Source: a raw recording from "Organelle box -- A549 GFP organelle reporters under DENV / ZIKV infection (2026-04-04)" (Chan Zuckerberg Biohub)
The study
Live A549 human lung adenocarcinoma cells, each well carrying one GFP-tagged organelle marker, were imaged in 3D every 6 h on a spinning-disk confocal under three conditions: uninfected, Dengue virus-infected and Zika virus-infected. For this marker there is one well per condition, with several fields in each.

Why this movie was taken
It is one of 8 uninfected control fields (well C1) for comparison with the infected wells; no virus was added. Nobody chose it for what it shows, so it may be uneventful. Left panel: GFP-tagged NCLN, an endoplasmic reticulum marker, as a maximum projection that may not span the cells' whole depth, reduced in size, gamma 0.7, fixed contrast; the brightest parts can saturate. Right panel: the same field in label-free phase, one plane, reconstructed from brightfield. Scale 0.352 µm per pixel. Only 5 frames, at 0, 6, 12, 18 and 24 h after the first; filming began a few hours after virus was added to the infected wells. Cells can move, divide or detach unseen between frames. No correction for bleaching, drift or focus was added. The predicted nucleus and membrane channels are not shown. Fields may overlap and are not independent replicates.

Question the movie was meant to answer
Without virus, what do the NCLN-GFP signal and the shape, number and arrangement of the cells do over 24 h?

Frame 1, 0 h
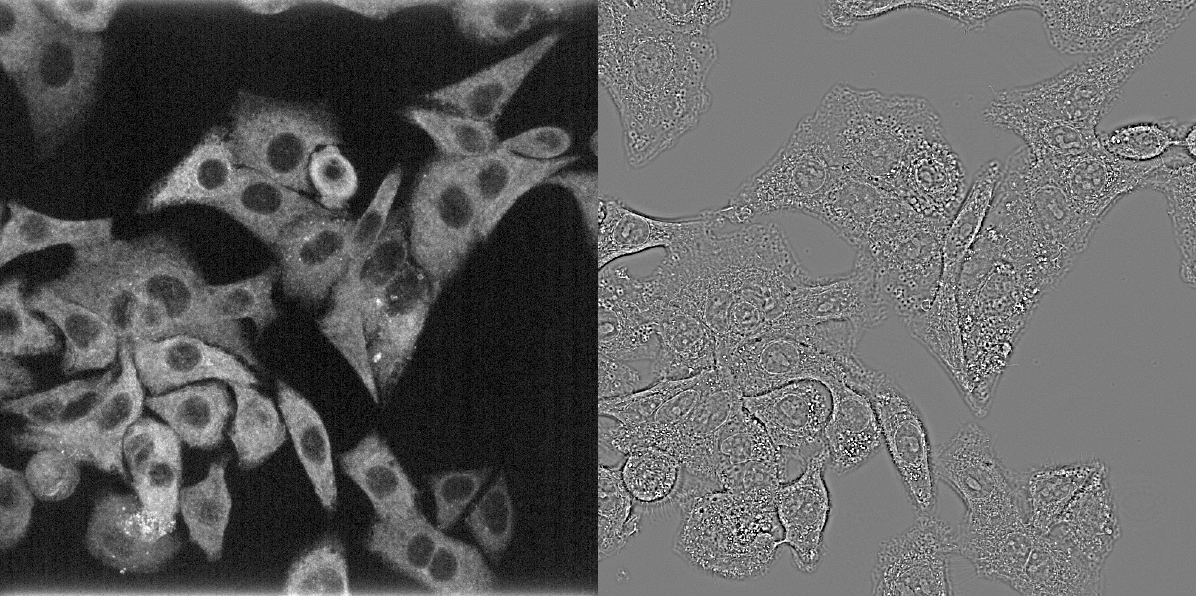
These are A549 cells, an epithelial line from a human lung adenocarcinoma, carrying GFP on NCLN (nicalin). Nicalin is an ER membrane protein; other work places it with NOMO and TMEM147 in a complex that joins the ribosome-bound translocon and helps multi-spanning membrane proteins insert and fold. Its signal therefore reports where ER membrane lies and, roughly, how much of the tagged protein it holds. Dengue and Zika viruses replicate on remodelled ER, so these virus-free cells set the baseline for normal ER layout, growth and movement.

The cells are subconfluent, spread in irregular islands with open substrate left to grow into. NCLN fills the cytoplasm and is largely excluded from the oval nuclei, with a faint nuclear rim in some cells, as expected for ER continuous with the nuclear envelope. Individual tubules are not resolved. Broad, flat cells look dimmer than compact or spindle-shaped ones, probably because thin cytoplasm stacks less ER, although expression may also vary. A few cells are rounded; one is bright yet keeps a dark central area, so mitosis cannot be assumed. Bright puncta cluster in a few cells, perhaps lysosomes holding degraded tagged protein or autofluorescent material, so puncta already exist without virus.

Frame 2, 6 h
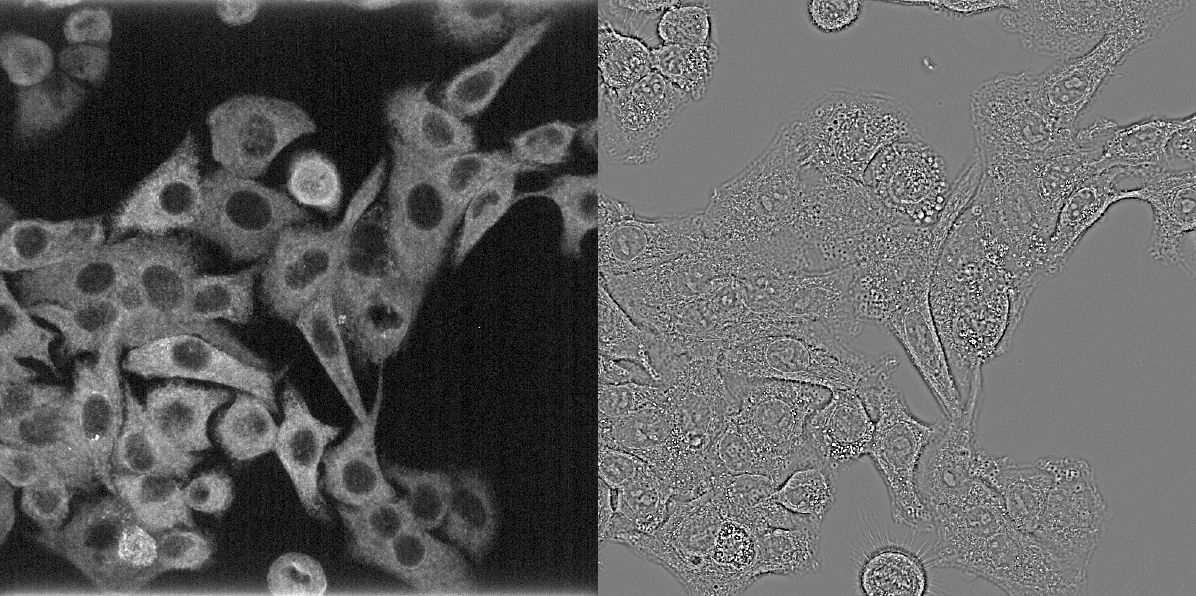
Without virus, the cells keep moving and regrouping while their ER layout holds: NCLN still fills the cytoplasm and spares most nuclei, with no general brightening or new clustering. A spindle cell of the central island now meets a thin process from the lower island, bridging ground that was open. Phase shows cell texture across some NCLN-dark gaps within the islands, so the dark areas partly mark thin lamellae with little ER rather than bare substrate.

At the lower edge a cell has rounded up with retraction fibres radiating from it. A narrow, ragged NCLN-poor slit replaces its smooth nuclear oval, so it is probably in mitosis, when ER is kept outside the spindle [PMC9066052], though no chromosomes are labelled. The bright round cell in the upper island has lost its dark nuclear area, but here NCLN runs across the centre and phase still shows a faint round nuclear outline. If it is the same cell, ER overlying an intact nucleus fits better than mitosis. The lower-left puncta now sit with a compact, granular round body about 12 µm across, perhaps a dying or engulfed cell. Compact, rounded cells in the upper-left corner could be daughters or arrivals.

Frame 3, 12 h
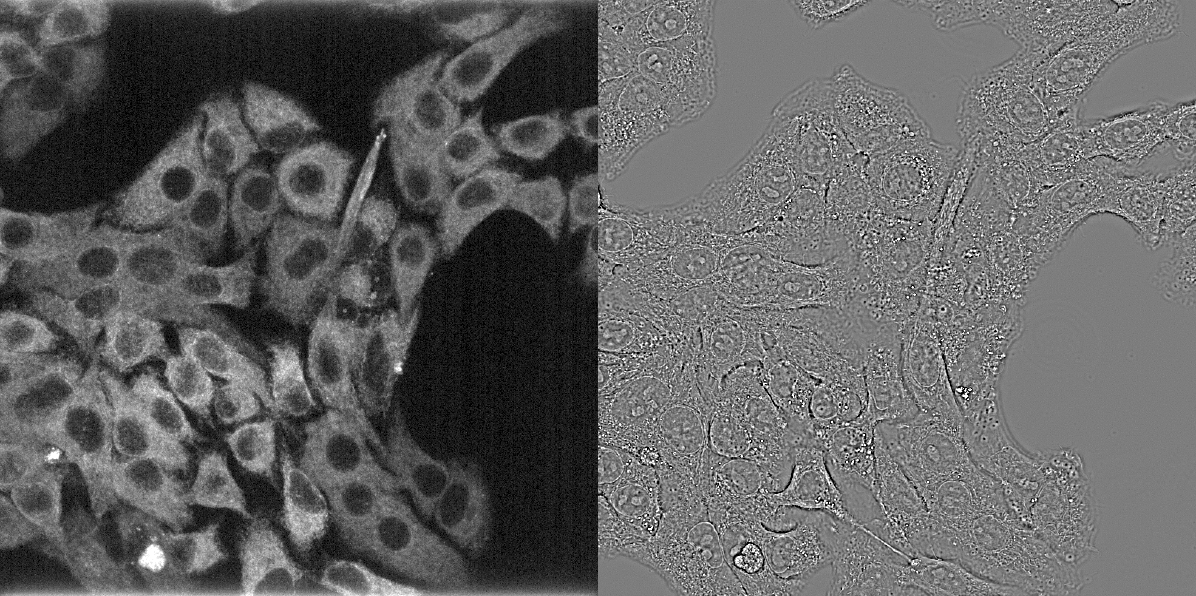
The uninfected population is still growing and closing gaps. Cells have spread into the ground between the central and lower islands, leaving in phase an almost continuous sheet with a smooth, concave margin at the remaining clearing. More compact, nucleated cells now crowd the upper island and the centre. Division probably contributes, though arrivals could too.

The lower-edge round cell and its retraction fibres are gone, and spread cells occupy that area. That fits completed mitosis and respreading, but parentage cannot be traced over 6 h. Where the bright round cell sat in the upper island, a flatter, dimmer cell shows a clear nucleus, so if it is the same cell, it recovered or divided rather than died.

NCLN keeps its cytoplasmic pattern, with clear nuclear rims in several compact cells. The granular body at lower left has shrunk into a brighter, lobed remnant, strengthening the dying-cell reading. Other bright bodies and scattered puncta suggest some turnover without virus.

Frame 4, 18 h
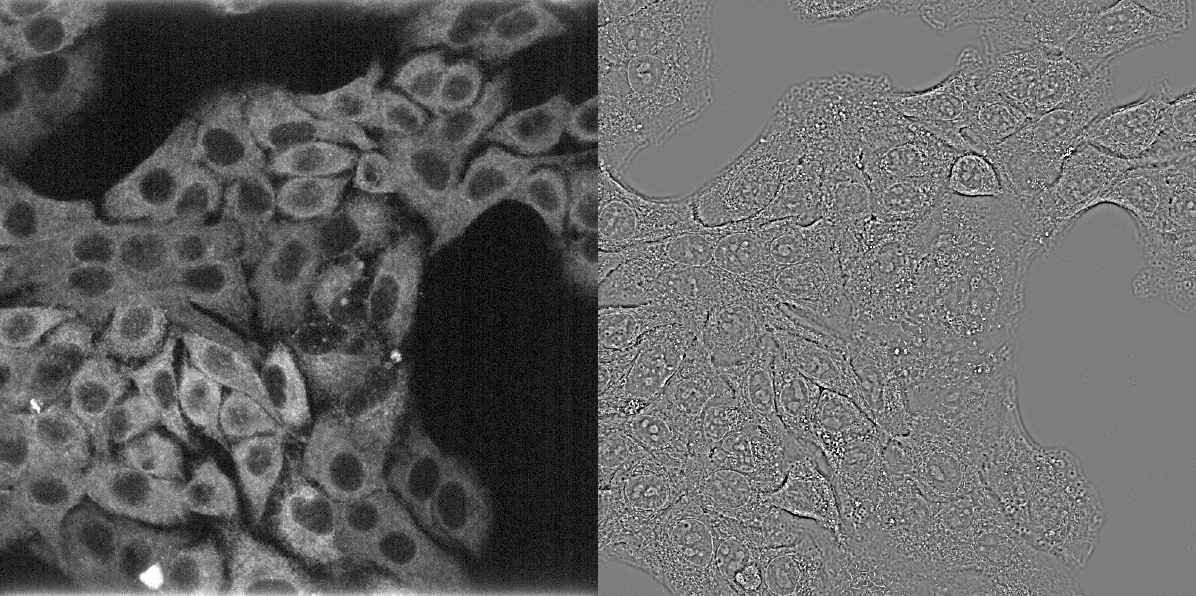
The uninfected cells are still filling in their sheet, mainly by closing the notch between the central and upper-right islands, where NCLN-positive cells now occupy ground that was open. The large clearing on the right persists, so local closure is faster there, perhaps because cells advance from both sides.

Near that junction, where one large cell with a single nucleus sat, two similar spindle-shaped cells now lie side by side with matching NCLN levels. They are probably its daughters, although the division itself was not seen. The long, thin spindle process beside it has gone; a small, compact cell with a sharp phase edge now sits near its former tip and may be the same cell after retracting.

NCLN remains cytoplasmic and spares the nuclei, so crowding has not visibly reorganised the ER. The dim central area keeps its rounded NCLN-poor zones and puncta, perhaps vacuoles or nuclei with lysosomal material. The bright lower-left remnant also persists, consistent with slow clearance of debris.

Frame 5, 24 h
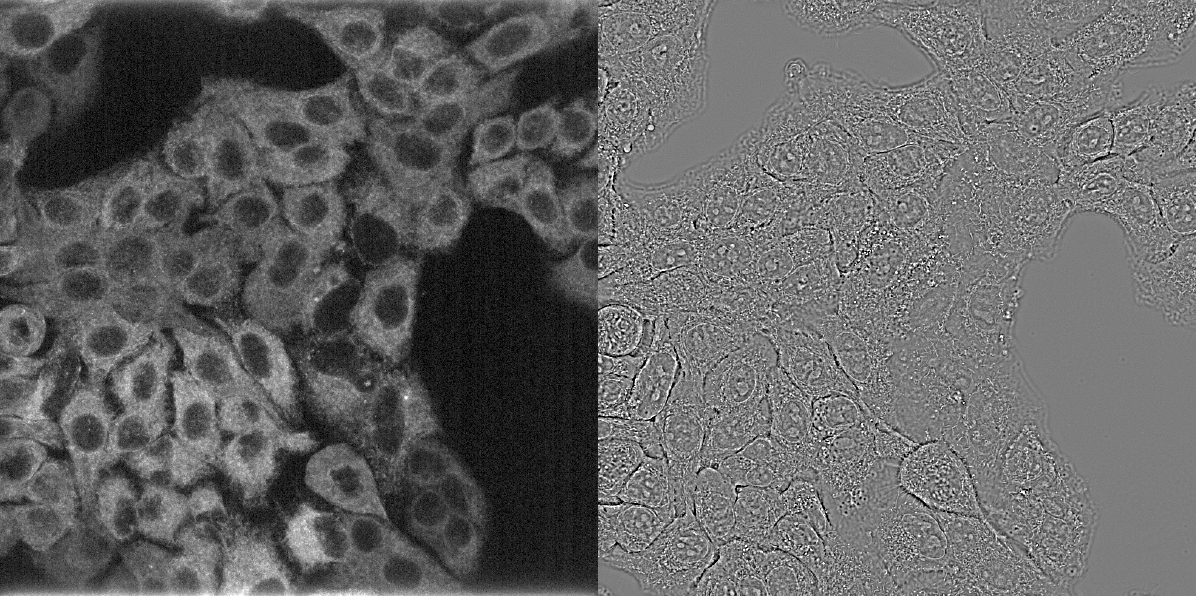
Without virus, the cells keep packing into a sheet and their ER layout still holds. NCLN remains cytoplasmic and spares the nuclei, with no new ER clustering across the population, so the 24 h baseline is crowding and local turnover. Cells from the upper-right island have advanced into the top clearing, which lost about a quarter of its area, while the large right-hand one shrank only slightly.

Near the lower centre, what was probably a broad, flat cell with a smooth oval nucleus has drawn up into a compact teardrop with a sharp phase edge and a long tail. Its nuclear outline is no longer visible in phase, and NCLN now spares a smaller, ragged area (from about 115 to 70 µm²). It is probably in mitosis, when the nuclear envelope breaks down and ER is kept outside the spindle [PMC9066052], although no chromosomes are labelled. A rounded cell at the left edge has a similarly ragged NCLN-poor centre and may also be dividing.

Both bright lower-left bodies are gone: shed, engulfed or carried out of view. The central NCLN-poor zones are smooth ovals, some larger and darker than nearby nuclei and without clear nucleoli, so nuclei of flat, dim cells and vacuoles both remain possible. One lower cell keeps its bright ER beside the nucleus, so such asymmetry needs no infection.

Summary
These A549 cells spread, crawl, probably divide and die while keeping a continuous-looking ER. NCLN-GFP marks ER membrane: it filled the cytoplasm, spared nuclei and formed rims around some of them, as expected for ER joined to the nuclear envelope. At 0 h the cells formed loose islands. By 6 h a spindle process bridged two islands, and a rounded cell with retraction fibres and a narrow NCLN-poor slit was probably in mitosis; by 12 h spread cells occupied that spot. Spreading had by then largely joined the central and lower islands, and by 18 h the notch toward the upper-right island had filled. By 24 h cells were tightly packed, with advance into the top clearing, while the right-hand clearing remained. A flat cell near the lower centre had then drawn up and exchanged its smooth nuclear oval for a ragged NCLN-poor area, probably another mitosis. A bright lower-left body, seen from 6 h and probably a dying cell, persisted to 18 h and was gone at 24 h. Through this turnover, the ER pattern in most cells changed little.

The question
The movie answers partly. Cytoplasmic, nucleus-sparing NCLN persists in all five frames, without population-wide clustering. Median NCLN intensity within cells, after undoing the display gamma, stays within about 4%, while the brightest tenth of the cell area dims by about 13%, from spreading, mixing or uncorrected bleaching. Cell cover rises from about 64% to 81% of the field. Nuclear outlines rise from a little over 40 at 0 h to about 70 at 24 h by eye, faster than cover, so the cells become denser. Division probably contributes, but arrivals could too. Shapes shift from broad or spindle-like toward compact cells, and islands merge, clearest at 0, 12 and 24 h. Two other fields of this well also fill in (46 to 72% and 54 to 80%) with steady median NCLN and the same layout. One Zika field looks different: several cells hold compact, bright NCLN masses beside their nuclei at 12 and 24 h. Cell fates and fast ER changes are lost between frames, tubules are unresolved, and fields of one well are not independent replicates.

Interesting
1. Two neighbouring cells at the lower-right margin (0–18 h) are replaced by a cluster of four nuclei at 24 h. They may be sisters that divided within the same interval, as cycle lengths are similar in sisters of other cell types [PMC7018508]. Confidence is low to moderate, since cells could have moved in. Imaging every 10 minutes with a histone marker and FUCCI would tell.

2. Central cells beside the right clearing, already carrying puncta at 0 h, look patchy and NCLN-poor from 12 h, with large dark ovals at 24 h. They may be thin cells with broad nuclei, hold vacuoles, express little tagged protein or be senescent. The dimness is clear; the cause is not. Integrated 3D signal, a DNA stain, a second ER marker, LAMP1 and senescence staining would separate these.

3. A smooth, concave margin below the upper-right bridge is present from 0 to 24 h and advances little while gaps close elsewhere. A contractile actomyosin arc could hold it, but this is a guess. Test with live F-actin and myosin II imaging, then local laser cutting or myosin inhibition.

